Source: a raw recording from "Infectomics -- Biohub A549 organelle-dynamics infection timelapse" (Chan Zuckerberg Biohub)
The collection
Live A549 human lung adenocarcinoma cells carrying fluorescent reporters were filmed on Mantis, a combined label-free and light-sheet microscope, to follow organelles over time with or without virus. This experiment has fields labelled dengue virus (MOI 5) and uninfected controls.
This movie: one field of many, not chosen for what it shows. The archive labels it dengue, MOI 5, but that is doubtful: the well may be an uninfected control. Left, fluorescence: green is SEC61B (endoplasmic reticulum), magenta is pAL40 (viral infection reporter). From general knowledge, not the record, such sensors are anchored in the endoplasmic reticulum and enter the nucleus once cut by the viral protease. Right, label-free phase of the same field, one plane; not recorded in frames 13, 20-21, 24-25, 28, 34-36, 40-43, 46 and 50-52. There are 67 frames, 30 min apart, stated as 3 to 36 h after infection; 0.227 µm per pixel. Fluorescence is a projection that may not span the whole cell depth, shown at gamma 0.7 with fixed contrast; bright parts can saturate. Bleaching, drift and focus are uncorrected.

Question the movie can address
How do the cells, their endoplasmic reticulum and the reporter's brightness and location behave over time, if they change at all?

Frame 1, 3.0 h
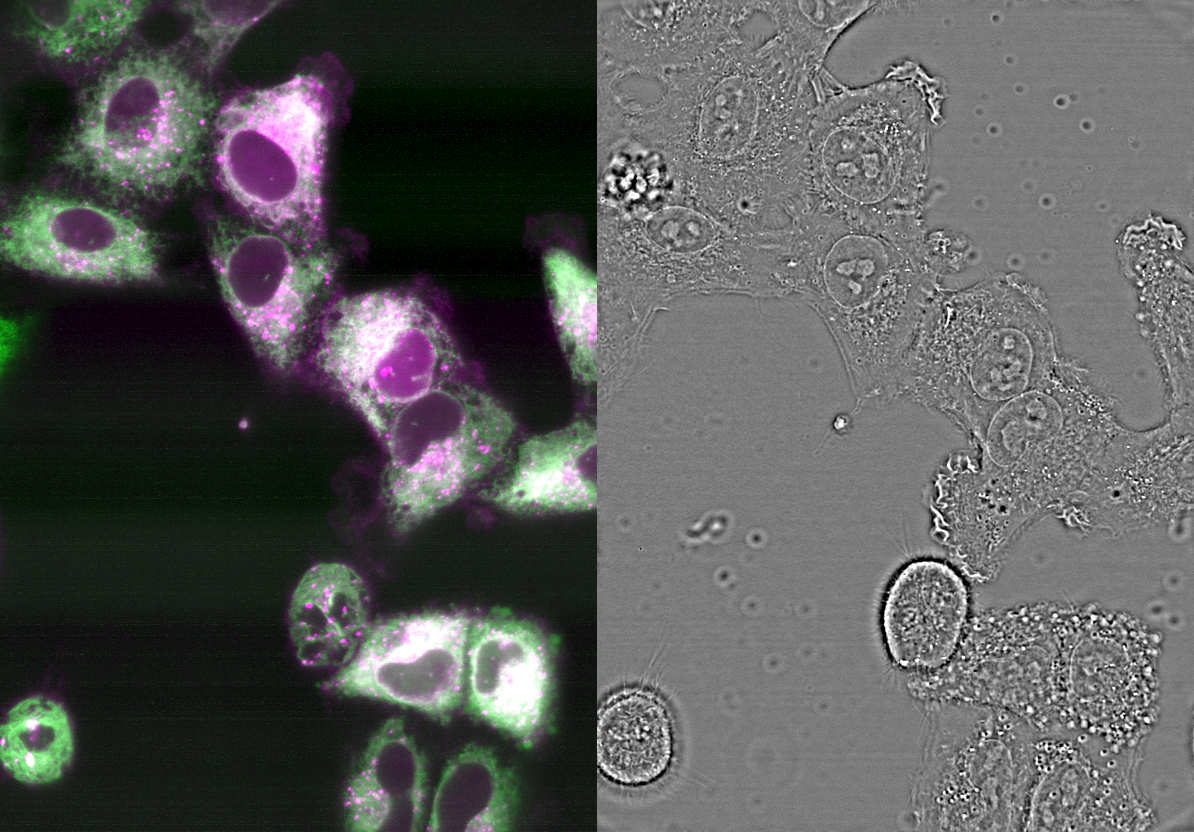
These A549 cells are lung epithelial tumour cells growing as a loose, unfinished sheet. SEC61B, part of the translocon that feeds new proteins into the endoplasmic reticulum (ER), outlines each cell's ER: dense around the nucleus, continuous with the nuclear envelope, and thinning to a network at the periphery. Dengue is known to translate and replicate its genome on this membrane. If pAL40 is an ER-anchored sensor, viral protease should release it into the nucleus, so the experiment asks whether that happens and whether the ER is remodelled. In a comparable sensor, nuclear entry began about 8 h after dengue infection (PMC9640912).

At 3 h the cells look healthy and active. Spread cells push out ruffled lamellipodia at free edges, and nucleoli are distinct within smooth nuclei. Two rounded cells hold on by fine retraction fibres, and ER membranes surround or cross dark, ER-free areas inside them; they are probably in mitosis, though phase alone does not show chromosomes clearly. A refractile, vesicular body at the left, sitting by a living neighbour, is probably a dead cell.

pAL40 varies greatly between cells, and the SEC61B-bright cell at the left edge shows none, so it could not report infection. Elsewhere pAL40 overlaps the perinuclear ER, collects in cytoplasmic puncta, perhaps lysosomes or aggregates, and faintly fills ruffles, so not all of it is ER-bound. Most nuclei carry a dim signal, about half their perinuclear level; one is brighter, with intense spots, in a cell whose ER pAL40 is also among the strongest. This is early for much viral protease, so high expression, background cleavage or unanchored reporter is likelier; only a later rise within the same cell would suggest infection.

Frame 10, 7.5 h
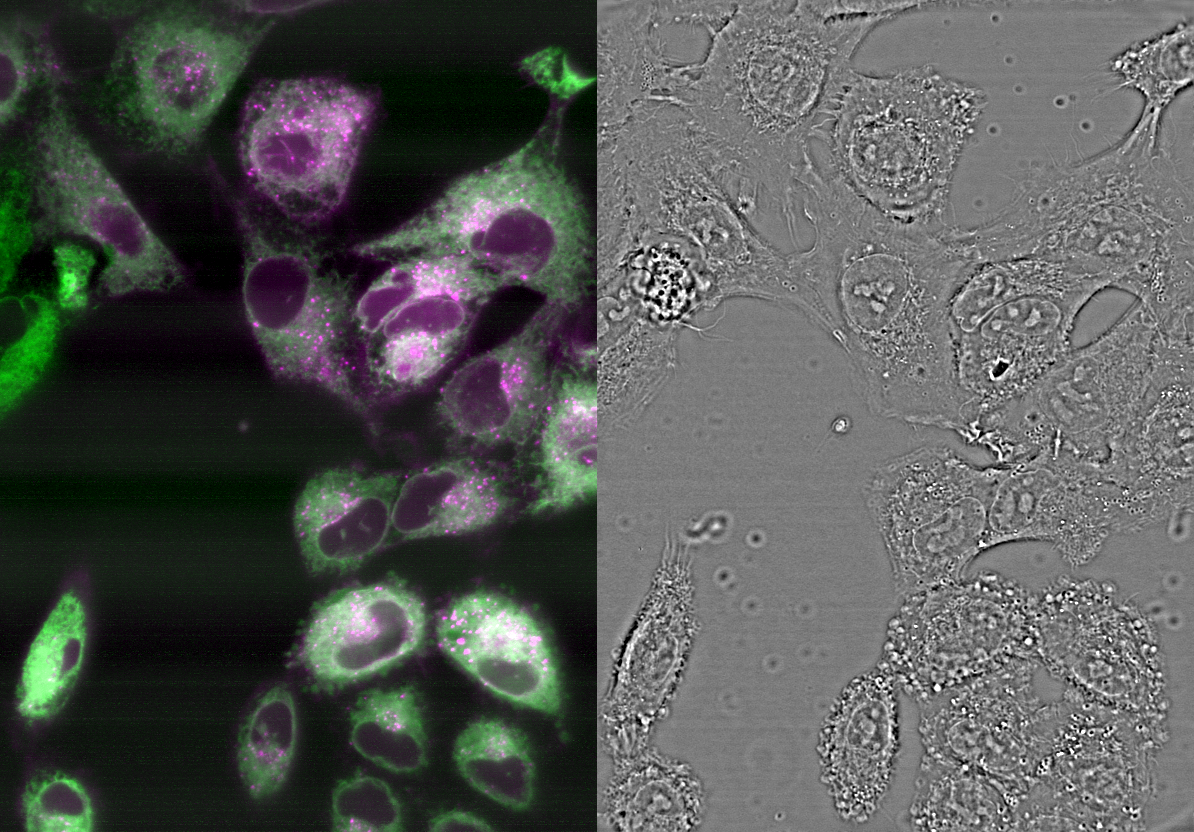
These A549 cells are mainly proliferating, with about six divisions in 4.5 h. Both cells that were rounded at 3 h had split and begun respreading by 4 h, confirming that they were in mitosis, and a third cell runs through division in about an hour: its nucleus is intact at 4 h, it is round with ER pushed around a central dark area (probably the chromosomes) at 4.5 h, and two daughters are present at 5 h. By 5.5–6 h SEC61B outlines a smooth nuclear envelope in each, as expected if ER membrane re-encloses the chromosomes. A neighbour rounds at 6 h and is two cells by 6.5 h. Lower down, one cell is round at 6 h and respreading at 6.5 h, and another goes from a folded nucleus at 6.5 h to two blebbing daughters at 7 h.

The third cell was the one with the bright, spotted pAL40 nucleus. Its daughters' nuclei fall to roughly half the mother's level but stay brighter than most neighbours', while their level relative to the surrounding ER changes little. That fits a strong expresser with a soluble fraction, its spots probably envelope folds before mitosis, rather than viral cleavage. A small refractile body appears beside the nucleus in one daughter at 7 h.

Elsewhere no sustained nuclear rise appears. The brightest upper cell loses diffuse cytoplasmic pAL40 but keeps its puncta; bleaching or turnover could explain this. Nothing here indicates infection.

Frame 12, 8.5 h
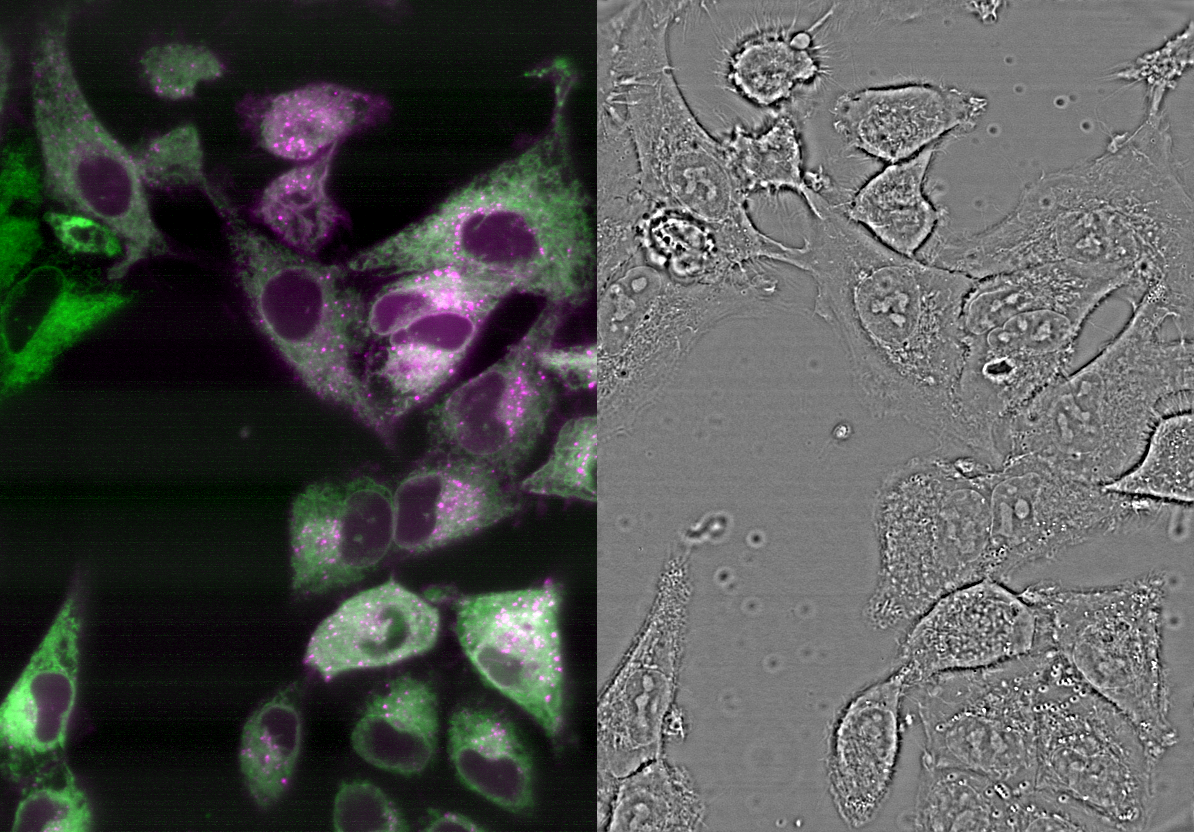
Proliferation continues: two more upper A549 cells complete mitosis within this hour. The strongly pAL40-positive cell still has a nucleus at 7.5 h, with bright streaks across it, probably nuclear-envelope folds of the kind known in prophase. By 8 h it has rounded, held by fine retraction fibres, and its ER surrounds a ragged ER-free centre where chromosomes probably lie; by 8.5 h there are two daughters. Its upper-left neighbour is still spread at 8 h, but ER strands now cross its nuclear region, consistent with envelope breakdown, and two compact cells occupy its place at 8.5 h.

No daughter yet shows a clear, smooth SEC61B nuclear rim, so nuclear rebuilding is probably incomplete. pAL40 puncta are present in both daughters of the brighter cell, so division shares them out rather than clearing them. In interphase neighbours, nuclear pAL40 stays dimmer than the perinuclear ER and their ER networks look ordinary. Infection remains unsupported, though 8.5 h is only about when a comparable reporter begins to enter nuclei (PMC9640912).

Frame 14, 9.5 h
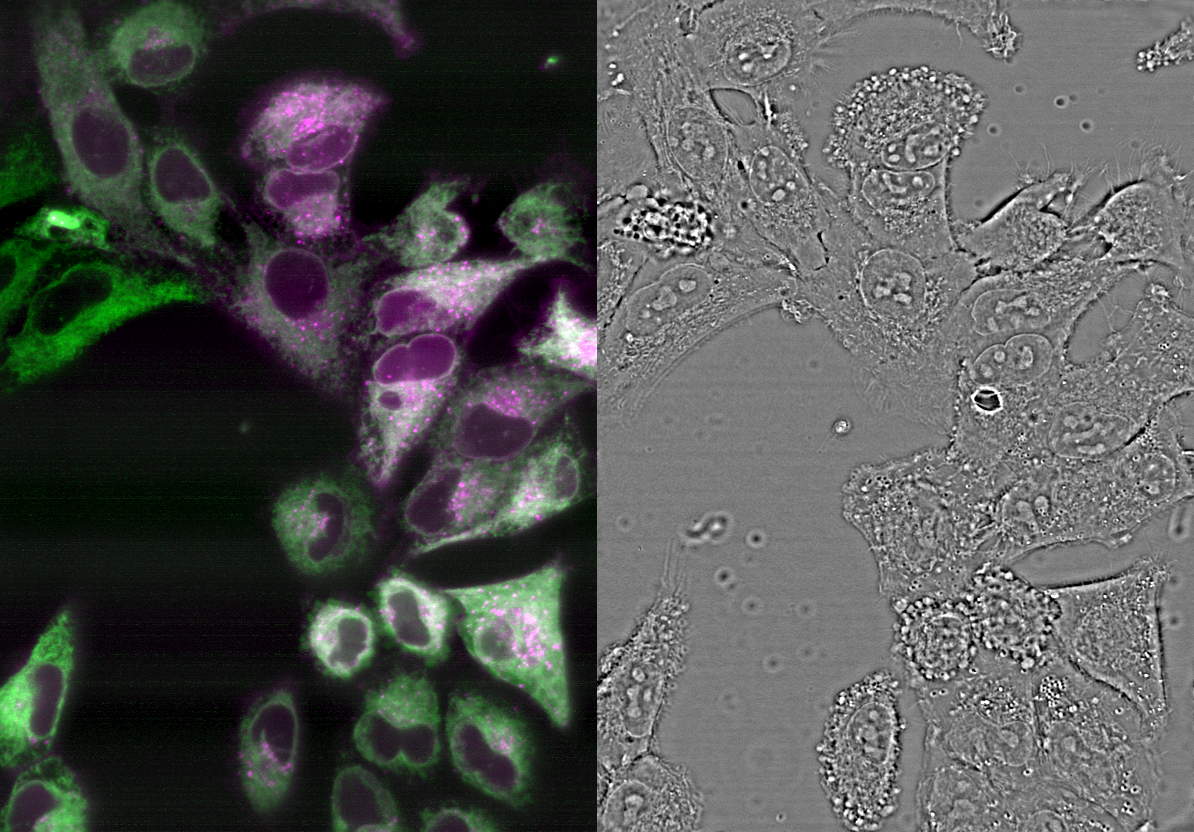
The A549 cells keep dividing, and the newest daughters are rebuilding their nuclei. The large upper-right cell goes from an intact nucleus at 8.5 h, through ER strands and pAL40 puncta filling the former nuclear area at 9 h, to two daughters at 9.5 h. A strongly SEC61B-positive lower cell also splits by 9 h, and its daughters have ER-bounded nuclei half an hour later.

The two pairs born by 8.5 h are ahead: folded or small nuclei at 9 h become smooth, SEC61B-rimmed nuclei with nucleoli by 9.5 h. In the pAL40-rich pair, nuclear signal returns as the envelope closes, and is stronger than in paler neighbours but still below the perinuclear ER. Import or trapping of already soluble reporter probably explains this better than new viral cleavage. In the central cell, one of the daughters born at 5 h, an ER-free hole opens around its growing refractile body, which displaces ER and is probably a vacuole or inclusion.

At the left, the refractile, vesicular cell body present since 3 h carries bright SEC61B clumps. It had moved across its living neighbours without spreading, so it is probably a dead cell; its SEC61B came into view only from 7 h, perhaps because it settled into the imaged depth. Interphase ER still looks ordinary.

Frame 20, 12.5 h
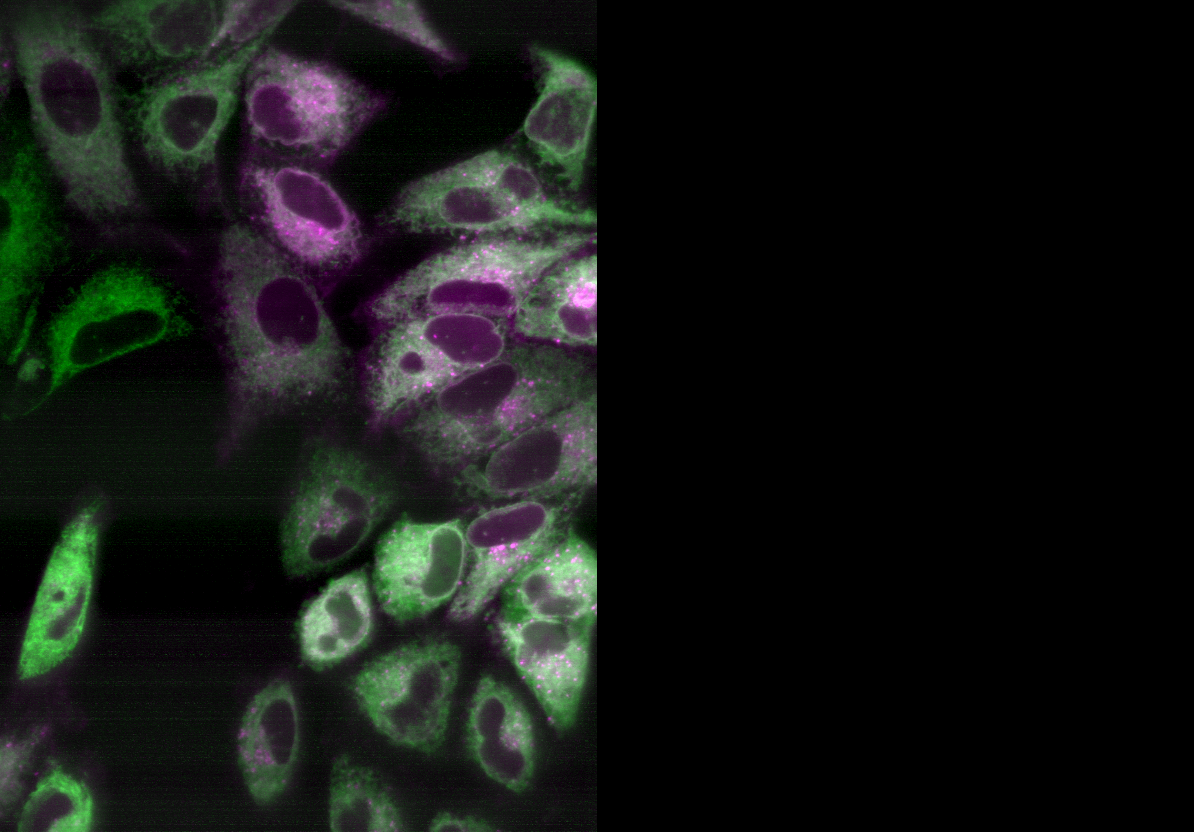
The A549 sheet keeps proliferating and knitting together, with no sign that virus is altering it. The triangular pAL40-speckled lower-right cell is spread at 9.5 h, rounded at 10 h and two cells by 10.5 h, with ER-bounded nuclei clear by 11 h. The upper-right daughters flatten and extend ER outward; one keeps a large nucleus beside a smaller ER-rimmed compartment, perhaps a lobe or a micronucleus from imperfect segregation. An elongated cell loses its long SEC61B-rich tail between 12 and 12.5 h, probably by retraction during migration.

The dead cell body at the left stays refractile and vesicular, loses most of its visible SEC61B signal by 10.5 h and drifts off its neighbour, as a detached corpse would. In the central cell, the small ER-free hole still coincides with the refractile body through 12 h, supporting a vacuole or inclusion.

In the pAL40-rich sisters, perinuclear reporter remains strong while nuclear signal shows no net rise, at roughly half to two thirds of the perinuclear level. That favours redistribution after mitosis over continuing viral cleavage.

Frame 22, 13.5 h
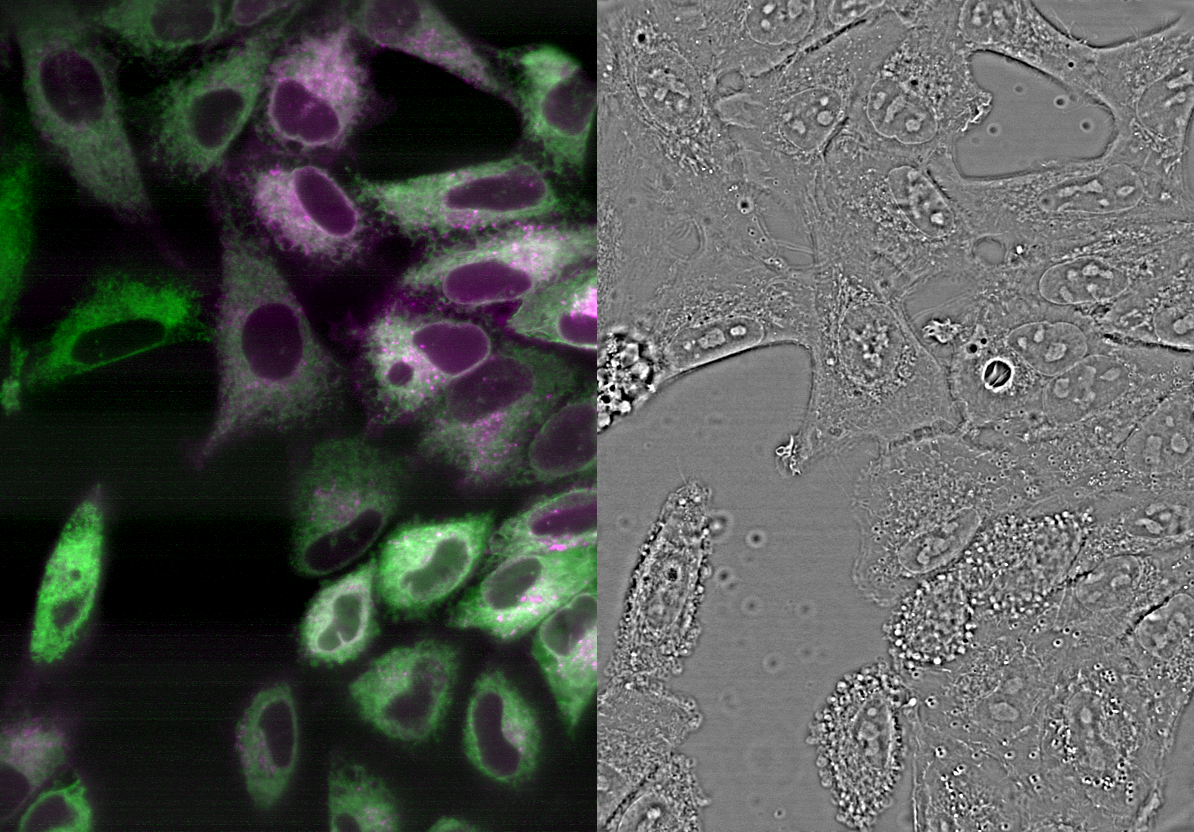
The A549 cells are spreading, migrating and smoothing their nuclei after the earlier wave of division; none visibly divides in this hour. In the upper-right daughter, the apparent two compartments become one elongated nucleus by 13 h and a smooth oval by 13.5 h, so my earlier micronucleus option was wrong: it was a lobe. The lower-right pair's indented nuclei also round out as the cells move apart, probably through envelope expansion and flattening.

A cell at the top extends toward the upper-right cell, helping enclose a cell-free gap. Phase shows several lower cells, including compact SEC61B-rich ones, studded with tiny round projections, while their nuclei and ER remain intact; these may be small blebs or other surface protrusions, not clear death. The central cell's ER-free hole still matches the refractile body, supporting an inclusion or vacuole.

The pAL40-rich sisters' cytoplasmic reporter dims without a nuclear gain, which bleaching, spreading or turnover explains better than cleavage.

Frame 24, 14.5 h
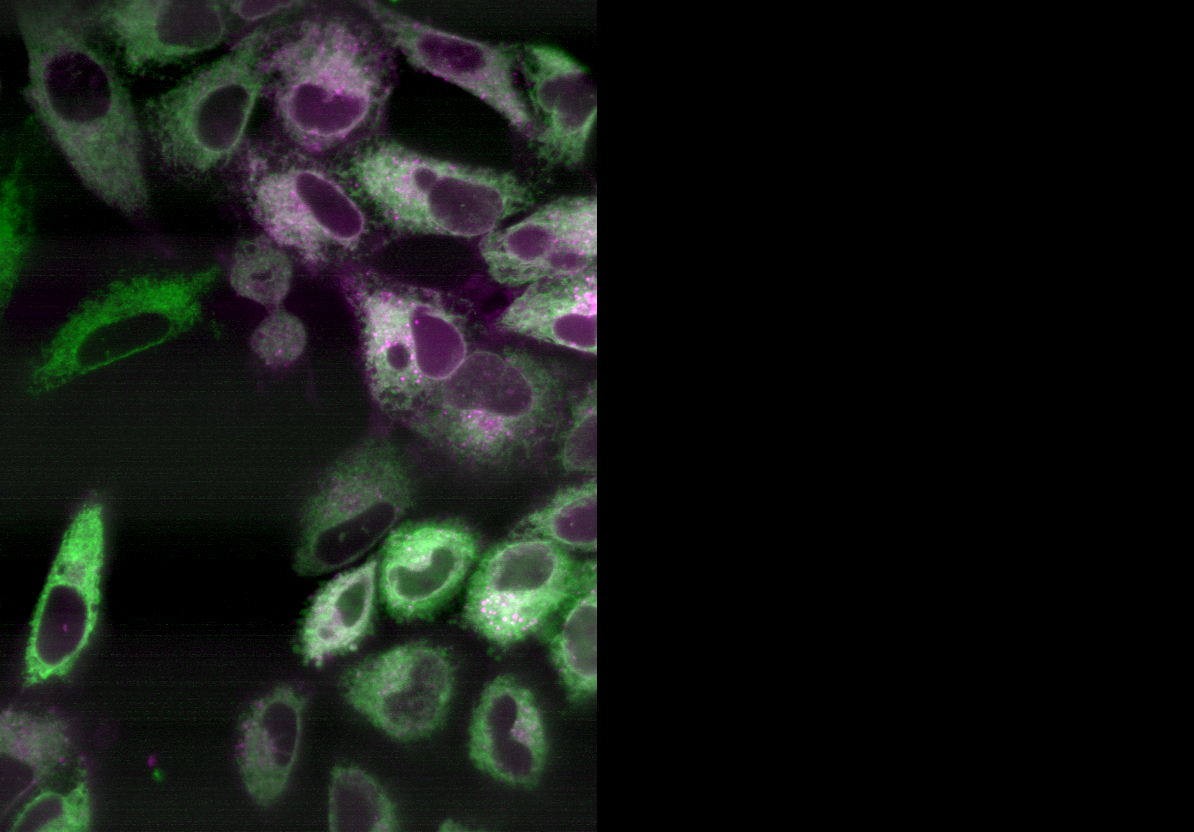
Another A549 cell completes mitosis: the broad, spread cell at the centre-left has an ordinary oval nucleus at 13.5 h, and by 14.0 h bright folds cross that nucleus with a pAL40 spot at its edge. At 14.5 h two small round daughters are joined by a narrow neck, so cytokinesis is nearly finished. One daughter keeps a small ER-free core, probably its chromosomes, and neither has a clear nuclear rim. This repeats the folds-then-division sequence seen at 7.5 h, strengthening the prophase reading.

The upper-right cell's nucleus becomes lobed at 14.0 h and sits beside a small SEC61B-rimmed compartment at 14.5 h; its neighbour also shows two compartments. My 13.5 h dismissal of a micronucleus was therefore too firm: a flexible lobe or an overlapped micronucleus both remain possible.

Lower SEC61B-rich cells have scalloped ER edges, so some surface projections may contain ER, though a focus change could contribute. No interphase nucleus shows a sustained pAL40 gain, so infection remains unsupported.

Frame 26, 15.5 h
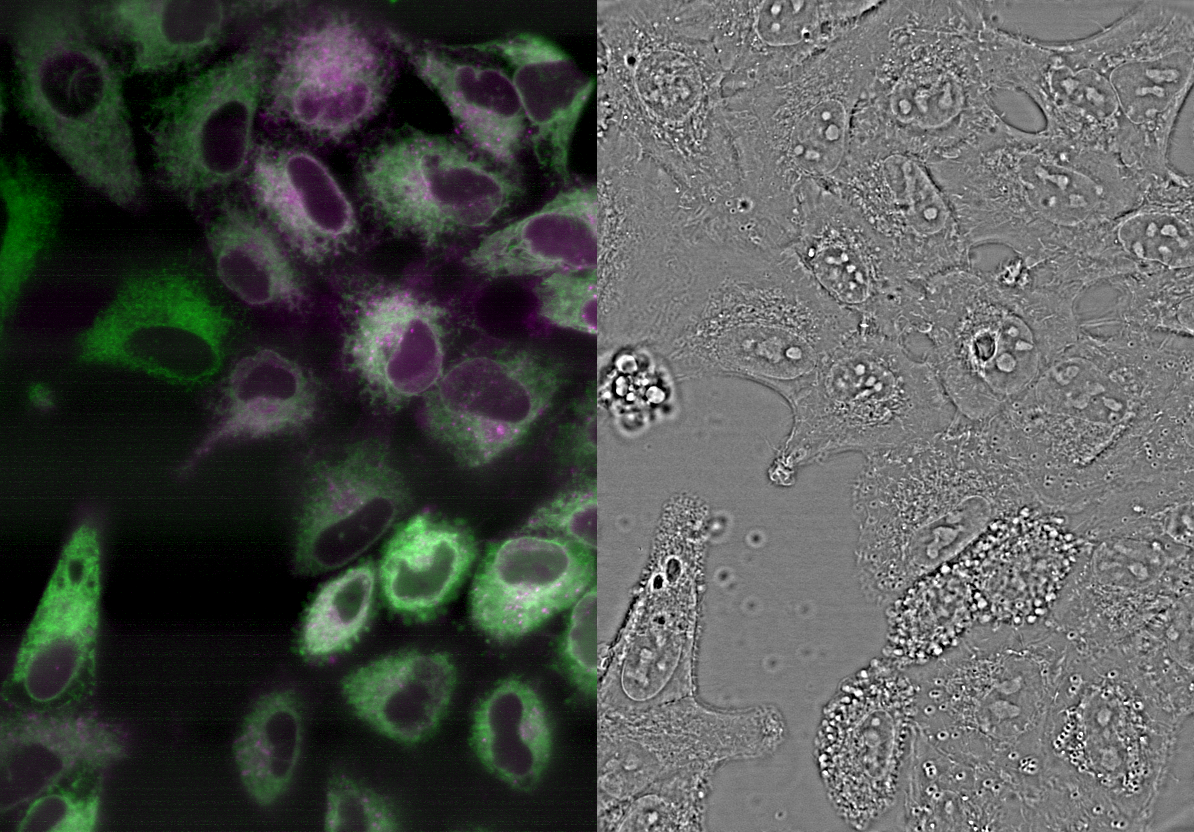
The newest A549 daughters finish dividing and return to interphase quickly. By 15.0 h the two round cells have separated, flattened and rebuilt SEC61B-rimmed nuclei, and at 15.5 h both have distinct nucleoli. The lower sister has become polarised, with a thin tail ending in a compact tip at the free edge. Their nuclear pAL40 returns only to a dim level, as expected if soluble reporter is re-imported or trapped.

The small compartments beside the nuclei of the upper-right cell and its neighbour merge into single outlines by 15.5 h, so flexible lobes now look likelier than micronuclei. In the central cell the ER-free hole moves against the nucleus, and a refractile body lies at the nuclear edge, again favouring an inclusion. The SEC61B-rich left cell shortens and broadens, probably as it migrates.

Fine folds now cross the upper-left cell's nucleus, possibly an early sign of mitosis. The studded lower cells keep intact nuclei, and infection remains unsupported.

